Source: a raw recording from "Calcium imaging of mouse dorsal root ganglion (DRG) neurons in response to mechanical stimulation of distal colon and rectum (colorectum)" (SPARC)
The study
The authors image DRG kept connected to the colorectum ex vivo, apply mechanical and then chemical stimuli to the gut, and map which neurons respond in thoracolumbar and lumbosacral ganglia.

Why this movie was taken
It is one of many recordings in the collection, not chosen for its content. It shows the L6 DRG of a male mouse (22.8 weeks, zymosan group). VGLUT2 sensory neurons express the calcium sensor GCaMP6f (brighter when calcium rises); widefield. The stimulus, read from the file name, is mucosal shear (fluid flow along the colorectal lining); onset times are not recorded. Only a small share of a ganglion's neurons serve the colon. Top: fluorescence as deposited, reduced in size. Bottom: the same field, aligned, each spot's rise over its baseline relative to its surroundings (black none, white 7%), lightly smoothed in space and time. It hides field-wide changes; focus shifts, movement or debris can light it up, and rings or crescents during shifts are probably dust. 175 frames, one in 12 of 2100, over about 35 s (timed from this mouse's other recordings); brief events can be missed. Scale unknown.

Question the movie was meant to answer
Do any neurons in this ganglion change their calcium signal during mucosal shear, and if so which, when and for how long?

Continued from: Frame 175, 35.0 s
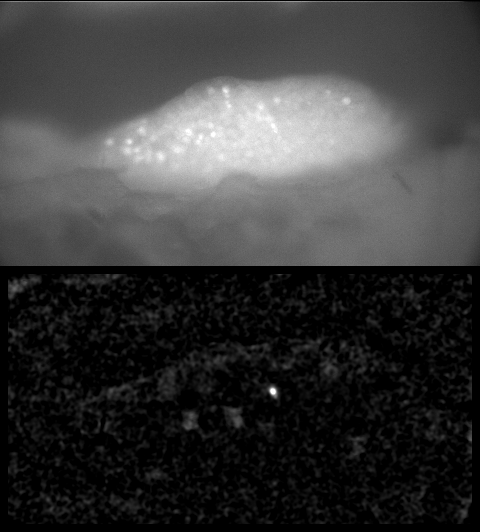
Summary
Colorectal endings turn mechanical force into spikes, and spikes reaching the DRG soma open calcium channels, so GCaMP6f brightens, then fades within one to two seconds as calcium is cleared [PMC6513768]. Activity in this L6 ganglion stayed sparse. The upper-edge neuron was already raised at 0 s, eased slowly from about 10 s, fell from 15 s and was near baseline by 21.5 s. The tapered-end neuron fluctuated, probably through intermittent spikes, until about 13.5 s. A spot at the upper margin, probably an out-of-focus neuron, rose from 1.6 s until about 9 s and again from about 13.7 to 22.5 s.

The mid-ganglion site holds two neurons about one and a half soma widths apart. The first rose from about 8.0 s, peaked near 10.9 s, kept about half its rise to 22.9 s, and was active again from 29.4 s. The second gave a brief response at 21.7 s, a bout from 23.1 to 27.2 s, and another from about 27.7 s to the end.

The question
The movie answers this partly. Calcium clearly changed in four individual neurons (upper-edge, tapered-end and two mid-ganglion) and probably in a fifth at the upper margin. Changes lasted from about half a second to about 20 s.

The movie cannot say whether shear caused any of this. The onset is unknown, two cells were active from the first frame, and no shared calcium rise marks a stimulus. In this ganglion's distension recording, active somata lie where the tapered-end and first mid-ganglion neurons sit. If these are the same cells, they could be muscular-mucosal afferents, a class that responds to both stimuli [PMC6513768], or spontaneously active. Brief events could be missed.

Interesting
1. Two adjacent somata were active at different times: the second took over near 23 s as the first faded, and they overlapped from 29.4 s. This could reflect neighbouring endings, coupling through satellite glia, which increases in DRG after colonic inflammation [PMC4602093], or chance. I am confident there are two cells, and not confident of any link. Separate high-speed traces, retrograde tracing from the colon and gap-junction block would test it.

2. The upper-edge neuron held raised calcium for about 15 s, then recovered over several seconds. This could be tonic firing, a slowly adapting afferent, or slow somatic clearance after zymosan. The long signal is certain; its cause is not. Timed, repeated shear with axonal recording, including stimulus-free periods and untreated mice, would separate these.

3. The upper-margin spot brightened twice, each time as the preparation jumped. The jumps might mark changes in flow that excited its ending, or only bring the soma nearer focus. A compact active soma at this place in the second-layer recording makes me fairly confident it is a neuron, but not that the jumps drove it. A flow record and imaging at that depth would test this.

4. Most bright somata in the tapered end showed no convincing response, while the mid-ganglion cells were inconspicuous at rest. Resting brightness may mainly reflect sensor level or depth and not excitability. Silent cells may simply not supply the colon. Colonic tracing and a final high-potassium stimulus would test this.

